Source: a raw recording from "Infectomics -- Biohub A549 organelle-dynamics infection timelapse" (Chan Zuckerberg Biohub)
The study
The archive collects 3D timelapses of live A549 human lung adenocarcinoma cells carrying fluorescent reporters, filmed on a combined label-free and light-sheet microscope. With this marker it holds uninfected fields (9, well A2) and dengue virus fields at MOI 5 (45, five other wells).

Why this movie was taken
It is one of the uninfected controls, with no virus or vehicle added, and was not chosen for what it shows. Left panel: fluorescence, green = SEC61B (endoplasmic reticulum), magenta = pAL40 (viral infection reporter). The record does not explain the reporter; from general knowledge, such flavivirus sensors are anchored in the endoplasmic reticulum and enter the nucleus once cut by the viral protease. Right panel: label-free phase, same field, one plane. 67 frames, 30 min apart, from 3 to 36 h after the other wells were infected; 0.227 µm per pixel. Fluorescence is a projection that may not span the cells' depth, shown at gamma 0.7 with fixed contrast; the brightest parts can saturate. Bleaching, drift and focus are uncorrected. Fields of one well can overlap.

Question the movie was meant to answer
Without virus, how do the cells, their endoplasmic reticulum and the reporter signal look and behave over this period, as a baseline for the infected wells?

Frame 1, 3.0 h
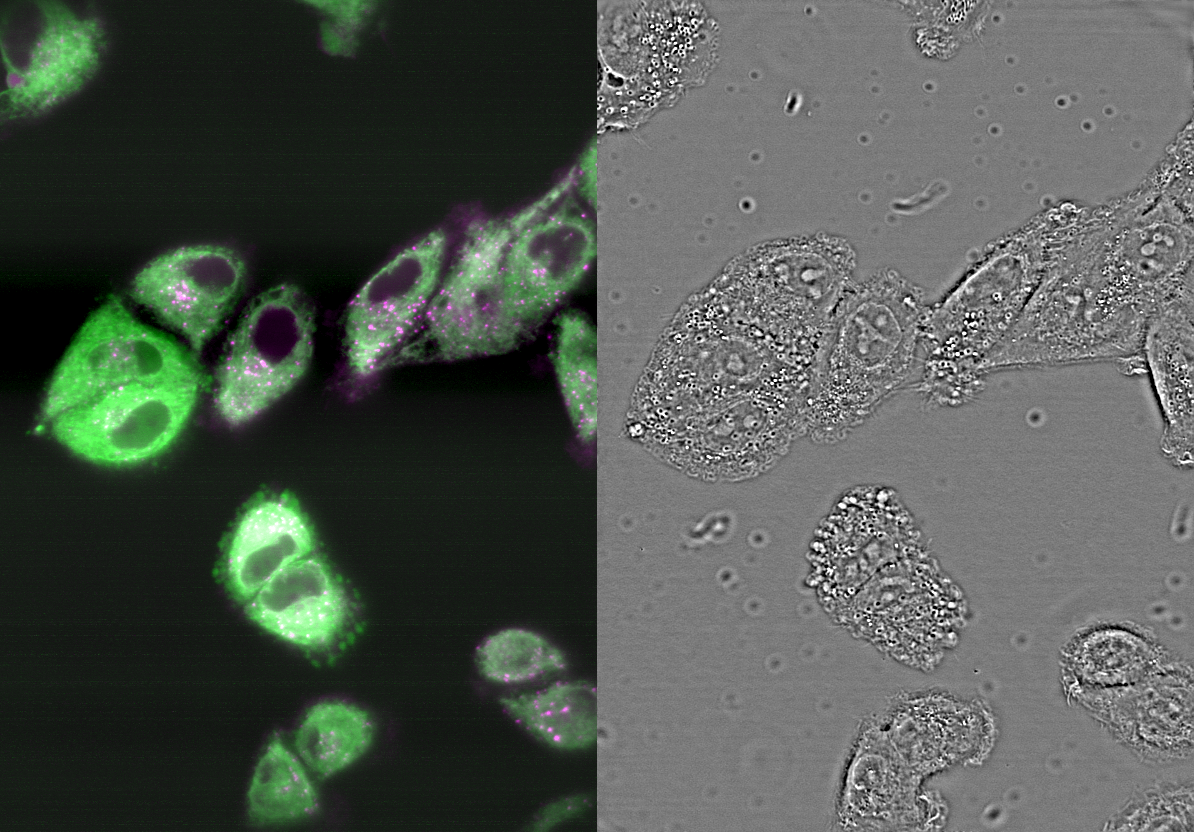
These A549 cells, from a human lung adenocarcinoma line, grow as spread, adherent islands. Their endoplasmic reticulum (ER), marked by the translocon subunit SEC61B, runs from the nuclear envelope to the periphery and makes membrane and secretory proteins. Dengue virus translates its polyprotein and replicates on this membrane, so the infected wells test whether the ER is remodelled and whether viral protease frees the reporter to enter nuclei. Here there is no virus, and the movie sets the baseline for both.

The cells look healthy. SEC61B fills the cytoplasm, rims the nuclei and resolves into a lacy network in thinner regions, while phase shows intact nuclei with prominent nucleoli and many granules, probably lipid droplets and endo-lysosomes. SEC61B level differs widely between neighbours, most likely reflecting uneven expression as well as cell thickness. One tightly apposed pair, perhaps sisters, is compact, with ER-marked knobs around its edge that suggest blebbing or incomplete spreading.

Most reporter follows the ER, rimming nuclei and filling the same network as SEC61B, as expected if it is still anchored there; a published sensor of this kind colocalises with the ER in uninfected cells (PMC9640912). Bright puncta, often clustered beside the nucleus, stand out above it but hold a small share of the signal; these could be lysosomes, Golgi or aggregates. No nucleus is strongly filled. The faint nuclear haze may be out-of-focus light or slight leak, and is the background against which activation must be judged.

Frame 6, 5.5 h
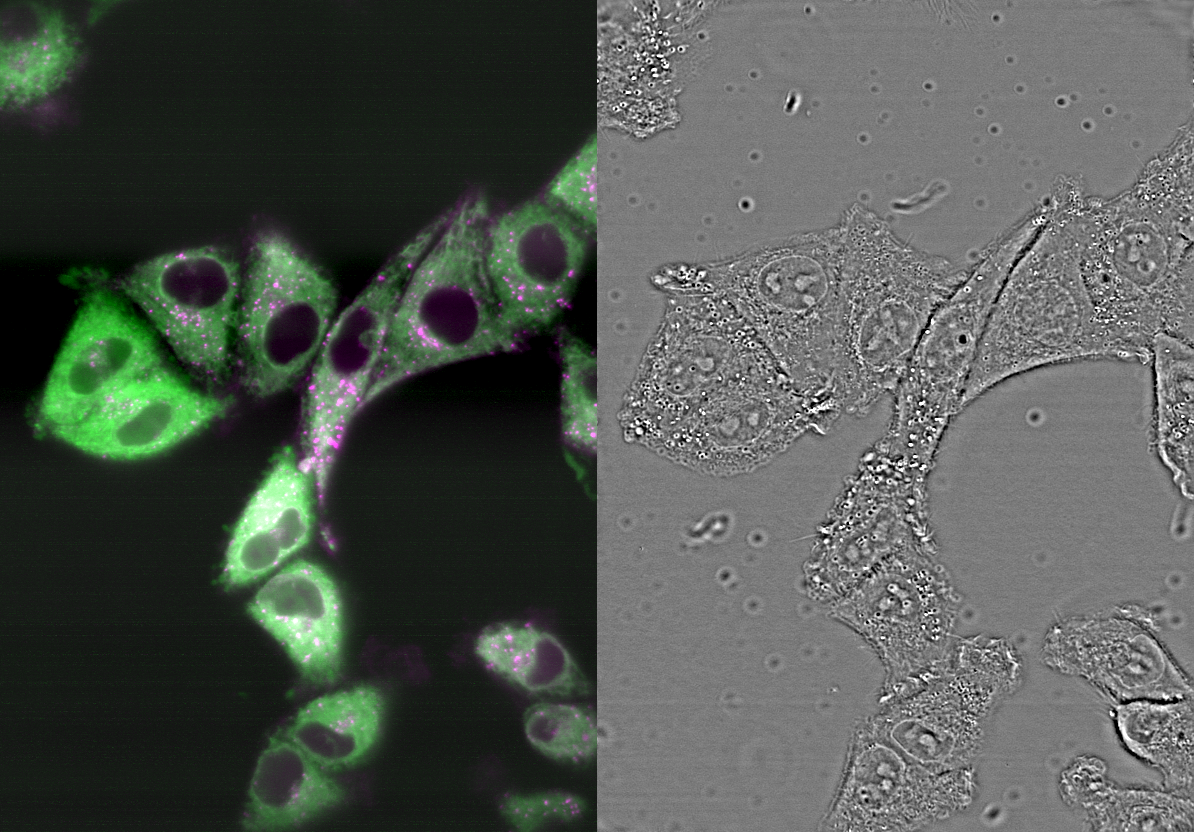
The uninfected cells are actively crawling and joining up, so movement and changes of shape belong to the baseline. The slender cell pushes out a ruffling tip, probably driven by actin. From about 4.5 h it narrows into an arm that reaches the compact pair by 5.0 to 5.5 h, and phase now shows once-separate islands linked in a chain. SEC61B fills the arm, in places as lengthwise strands, so the ER is drawn in behind the advancing edge, probably along microtubules.

The compact pair loses most of its marginal knobs and becomes angular, with its upper cell tapering toward the arm. That favours reversible blebbing or incomplete spreading over dying cells.

Reporter puncta enter the arm and gather there, as expected of mobile organelles. A faint reporter fringe also marks ruffles where SEC61B is scarce, so some reporter probably lies outside the ER, in cytosol or at the plasma membrane. Nuclei remain unfilled, with no sign of activation.

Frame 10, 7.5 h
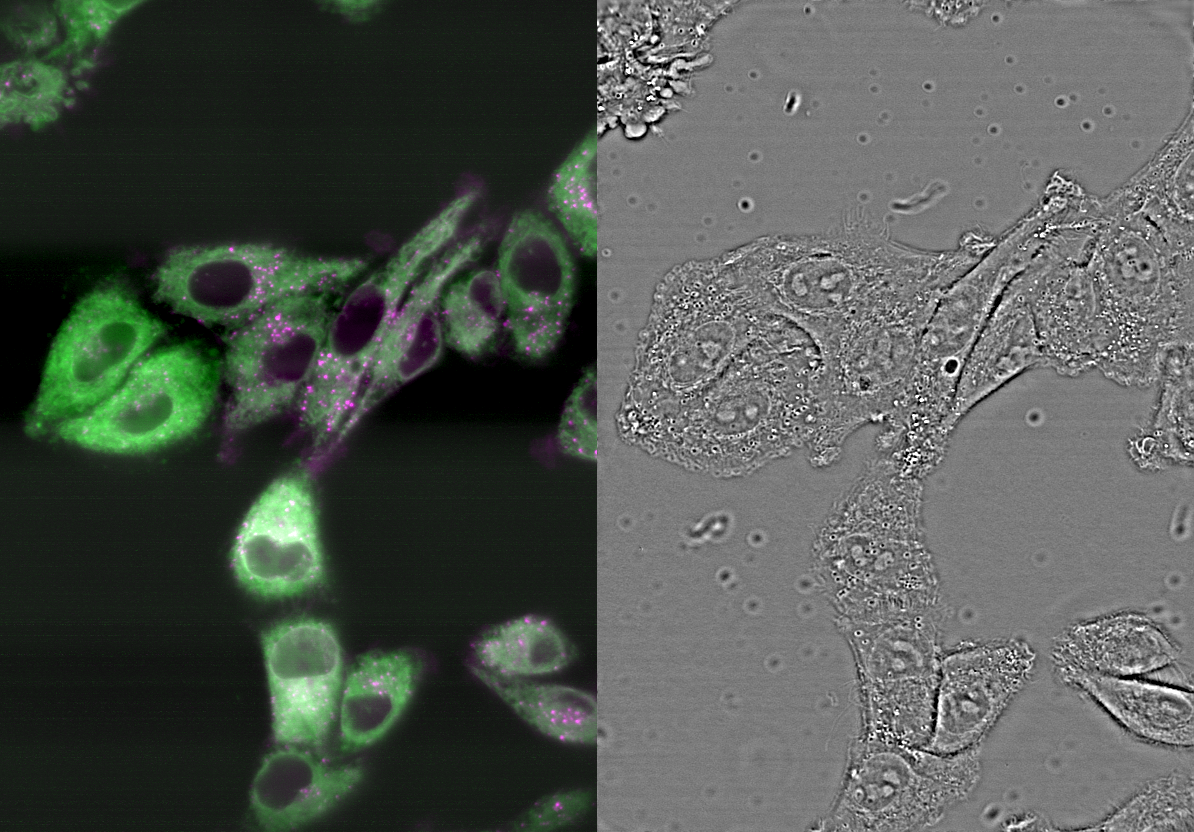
One cell divides and a second probably does, so proliferation is part of the uninfected baseline. Between 5.5 and 6.0 h, the broad cell beside the slender one rounds up and loses its ER-free nuclear outline, as expected when the nuclear envelope breaks down and its membrane merges with the mitotic ER. By 6.5 h two small daughters lie apart, each with a nucleus again outlined by SEC61B. They respread by 7.5 h, the lower one elongating along the slender cell.

The cell at the upper-left border has one smooth nucleus at 6.5 h. At 7.0 h SEC61B lines cut across its nuclear area, and by 7.5 h two bodies lie either side of a cleft with strong blebbing at the margin, which fits cytokinesis better than ruffling.

Reporter puncta persist through division. Open mitosis removes the barrier between cytoplasm and nucleus, yet the daughter nuclei show at most faint haze, so division here does not mimic activation.

The slender cell's arm proves transient: it thins at 6.0 h, leaves a fragment near its tip, then shortens into a broader, ruffling end. The compact pair's ER-rich bodies separate, but phase shows the cells still linked, probably through thin, ER-poor lamellae.

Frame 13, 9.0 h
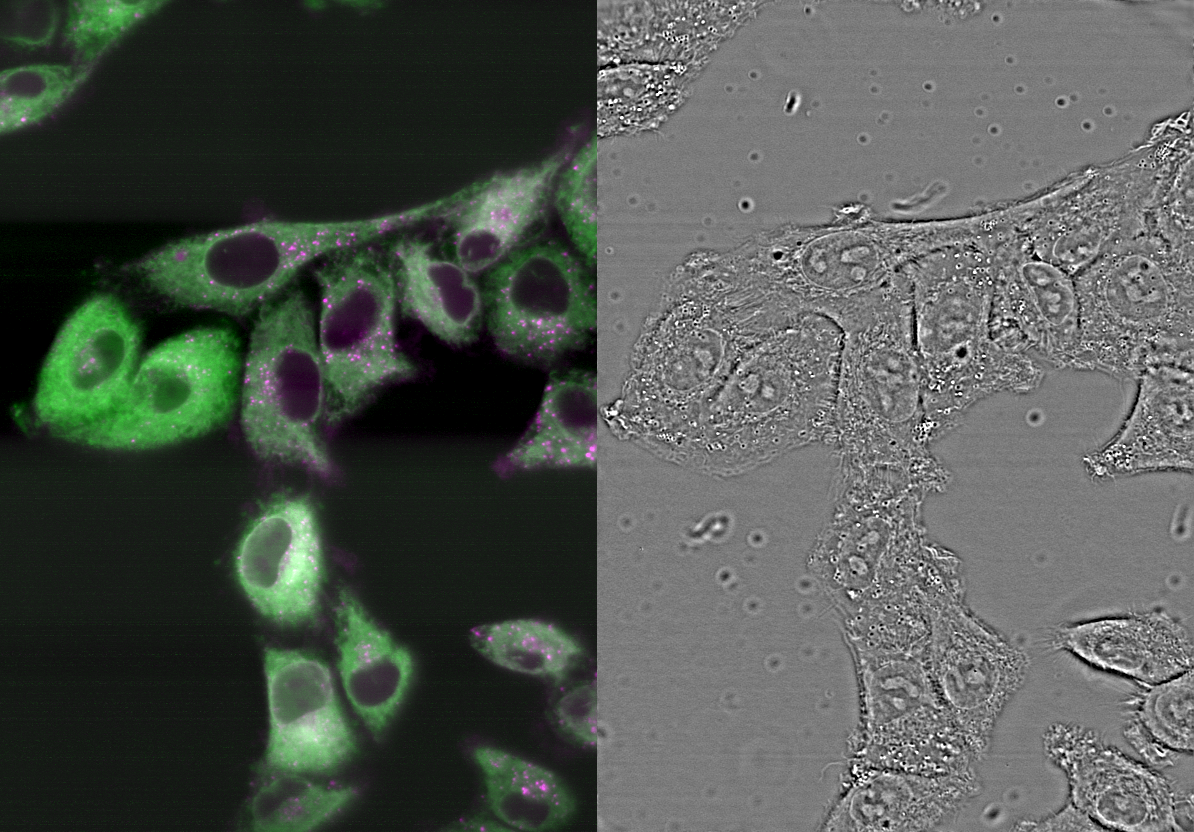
The uninfected cells keep rearranging within the connected island. After 7.5 h the lower daughter withdraws its tail and squeezes upward; by 8.5 h its nucleus has passed its sister's, and by 9.0 h it occupies the island's upper edge. The slender cell pulls in its long upper process by 8.5 h and becomes short and polygonal, so the elongated shape was temporary. A broad cell on the island's free edge extends an arm along that edge. SEC61B and reporter puncta follow the arm, and its smooth, concave border suggests contractile actin under tension.

In the compact pair's bright upper cell, the indented nucleus turns by roughly a quarter, and the dense ER shifts with its concave side. This probably reflects repositioning of the centrosome and microtubules, which could redirect ER without viral remodelling.

At the upper-left border, two cells with SEC61B-rimmed nuclei lie either side of the cleft by 8.0 h, their margins smooth. The violent lobing there was therefore most likely the blebbing of a dividing cell, not death. The reporter shows no nuclear filling in these daughters or in the cell squeezing along the edge.

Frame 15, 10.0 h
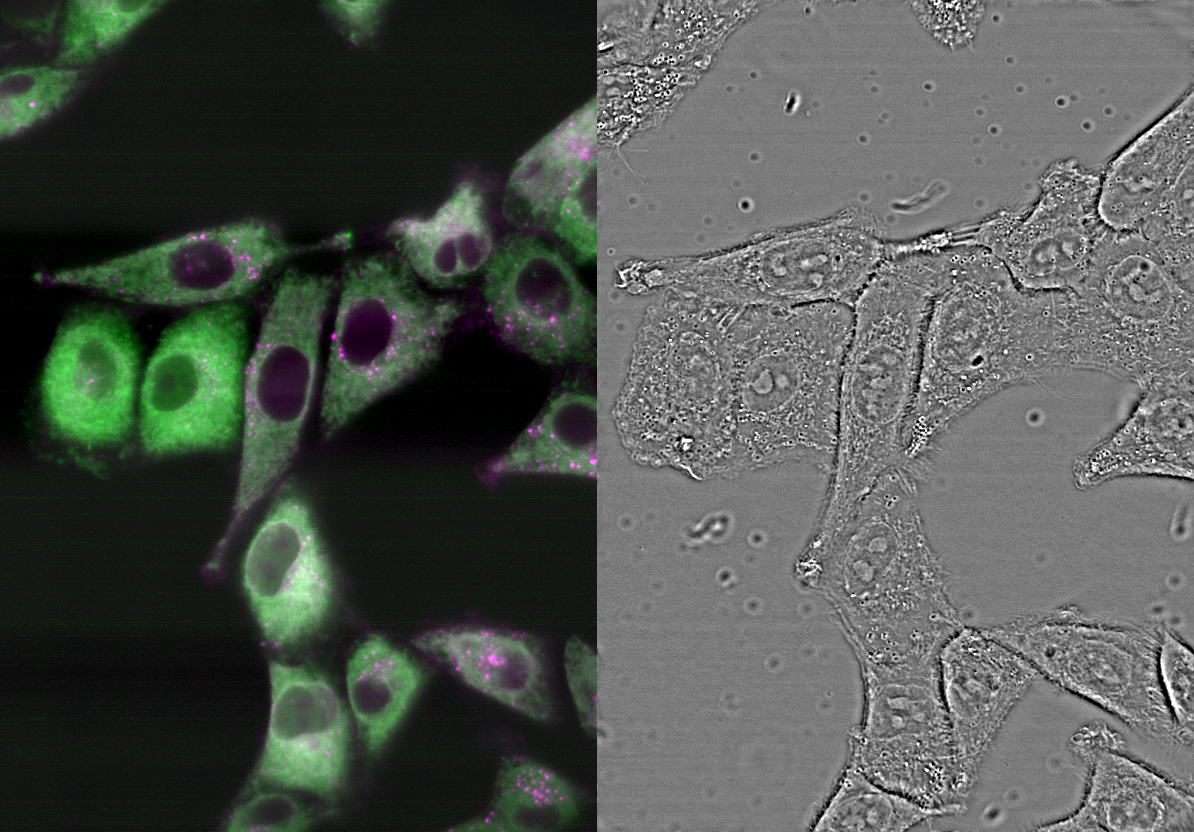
Contacts within the uninfected island break and form within an hour. The broad cell's arm along the free edge thins, then shortens between 9.5 and 10.0 h to a narrow stalk with an SEC61B-positive knob; in phase a thin strand still bridges the gap, probably retraction fibres under tension. Its opposite end now tapers to a ruffling tip, suggesting that its front-rear axis is changing. To the lower right, a neighbouring cell crawls in and touches the island.

The cell above the compact pair, which lies between the earlier slender cell and the bright-ER cells, elongates toward the pair. Its thin tip carries reporter but little SEC61B, so the ER trails the protrusion, as in the earlier ruffles. The slender cell itself stays polygonal beside it.

The daughters separate further. One nucleus goes from indented to elongated to two lobes divided by an SEC61B line, most likely a deep envelope fold during squeezing rather than division. Reporter puncta over the retracting cell's nucleus probably lie above or below it; no nucleus fills diffusely, so even this deformation does not mimic activation.

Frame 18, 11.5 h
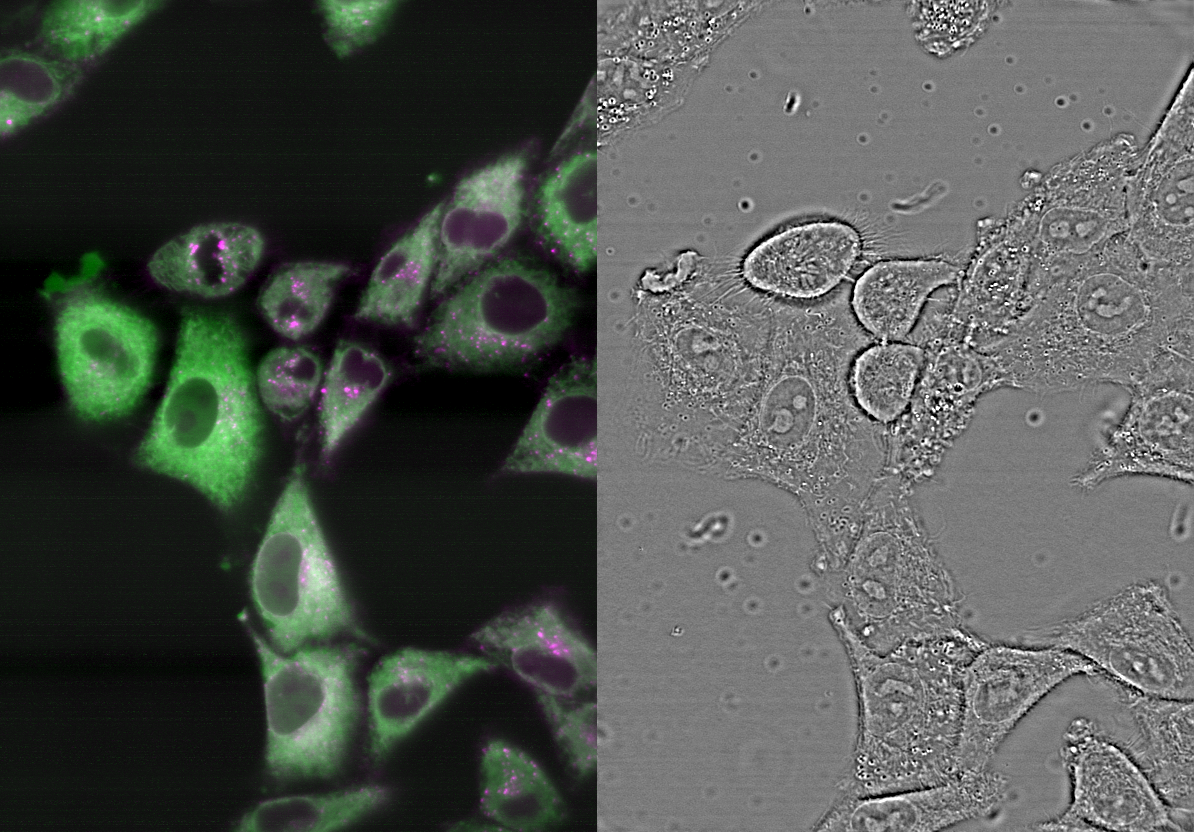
Three neighbouring cells enter mitosis one after another, so the uninfected island is proliferating strongly. The once-slender, now polygonal cell rounds up by 10.5 h and has separated into two daughters by 11.0 h. The tapered cell beside it, which had reached toward the compact pair, is in mitosis at 11.0 h and is two daughters by 11.5 h. The broad upper cell, still elongated at 11.0 h, is then rounded, with SEC61B excluded from a central band, probably the metaphase plate. The close timing could reflect shared ancestry or chance.

Retraction fibres radiating from the rounded cell probably retain its adhesion. Reporter puncta flank the chromosome zone, then gather beside daughter nuclei, favouring microtubule-transported organelles such as endosomes or lysosomes. SEC61B again outlines daughter nuclei, some indented, and none fills with reporter, so two more completed divisions do not mimic activation.

As the dividing cells contract, the bright cell to their left and the compact pair's upper cell extend toward the vacated space.

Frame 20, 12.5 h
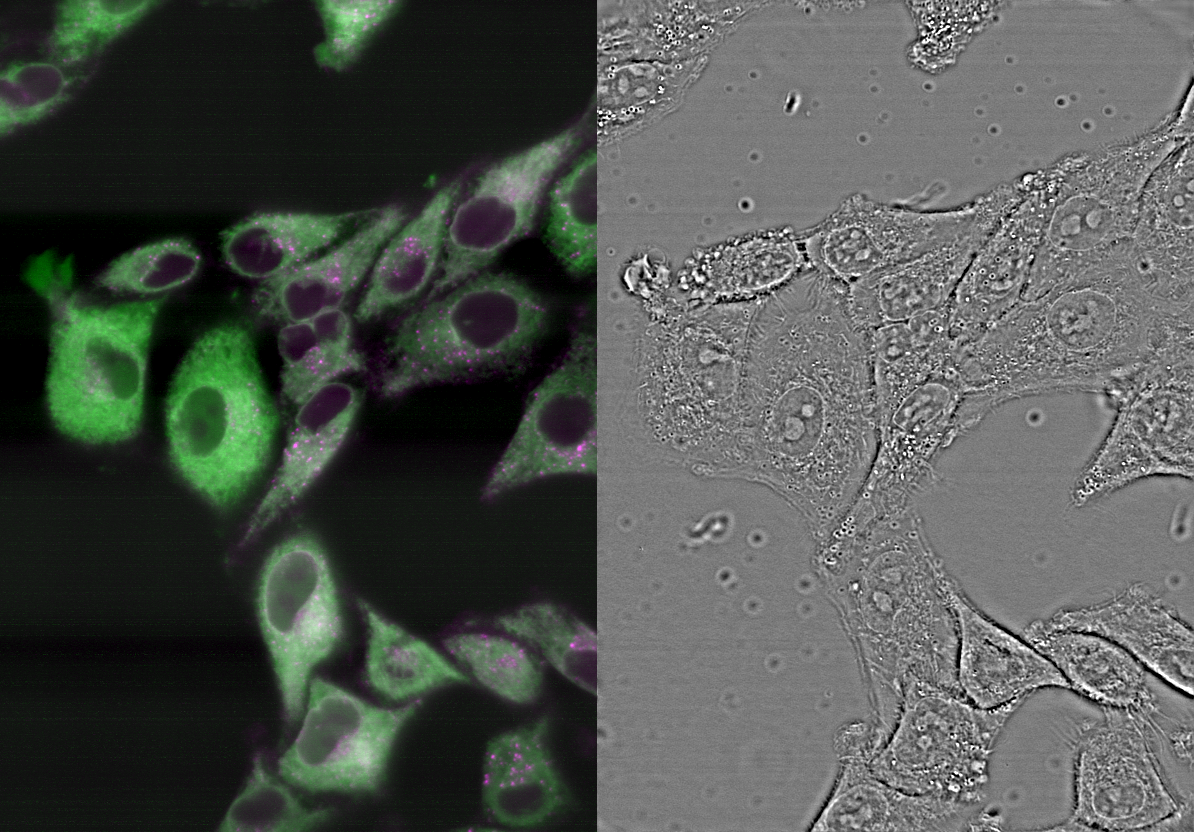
The rounded cell completes mitosis, and its neighbours' daughters flatten back into the uninfected island. Its metaphase figure has become two separate daughters by 12.0 h. By 12.5 h both have larger SEC61B-rimmed nuclei, but the right daughter has spread along the island's edge while the left stays compact. Phase shows short strands between them, perhaps an intercellular bridge or retraction fibres.

Several post-mitotic nuclei are lobed, with SEC61B lining the clefts. One, in the cell wedging downward between its neighbours, goes from two lobes at 12.0 h to a smooth oval by 12.5 h, so lobing can resolve quickly. Envelope reassembly around uneven chromatin may contribute alongside squeezing, which the earlier notes emphasised.

The bright mitotic reporter clusters give way to smaller, scattered puncta, probably as microtubules reorganise. Daughter nuclei carry only the faint haze also seen in non-dividing cells, again without activation.

In the compact pair, the upper cell withdraws its ER-filled upper taper and elongates downward alongside its partner.

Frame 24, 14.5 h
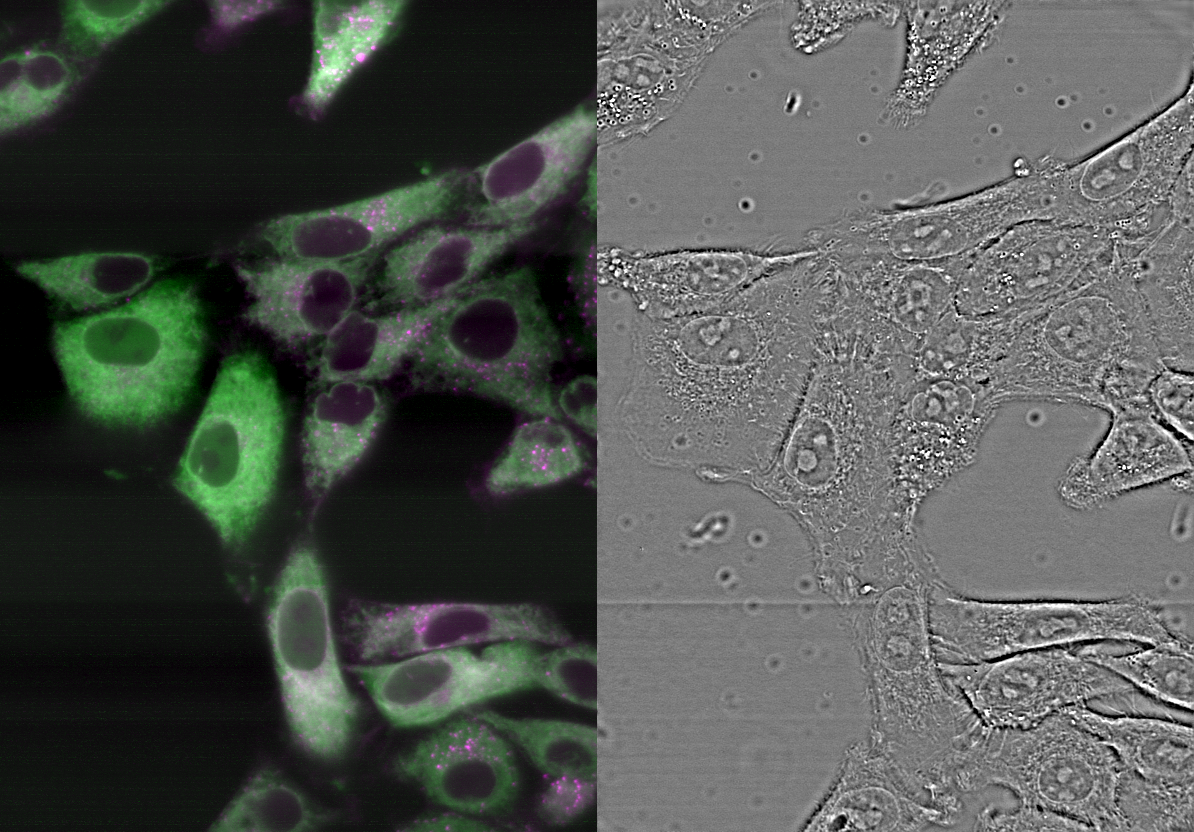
Another uninfected cell divides, while its neighbours reshape the island by crawling and retracting. The pointed cell across the gap rounds up by 13.0 h, with SEC61B excluded from an irregular central zone, probably the chromosomes. It is two compact daughters by 13.5 h, which are respreading by 14.5 h with reporter clusters beside the nuclei, as in earlier divisions.

The two lobed nuclei in the island's middle become smoother from 13.0 h. In contrast, the wedging cell's smooth nucleus indents again by 13.0 to 13.5 h and is scalloped by 14.5 h, when its long tail has shortened to a thin strand. Folding long after envelope reassembly favours mechanical load or lost tension, at least here.

Below, a reporter-rich cell crawls in to touch the long cell. The broad cell there frees its lower end and, apparently, swings alongside the newcomer between 14.0 and 14.5 h. SEC61B follows these shape changes, and the reporter stays punctate, with no nucleus filled.

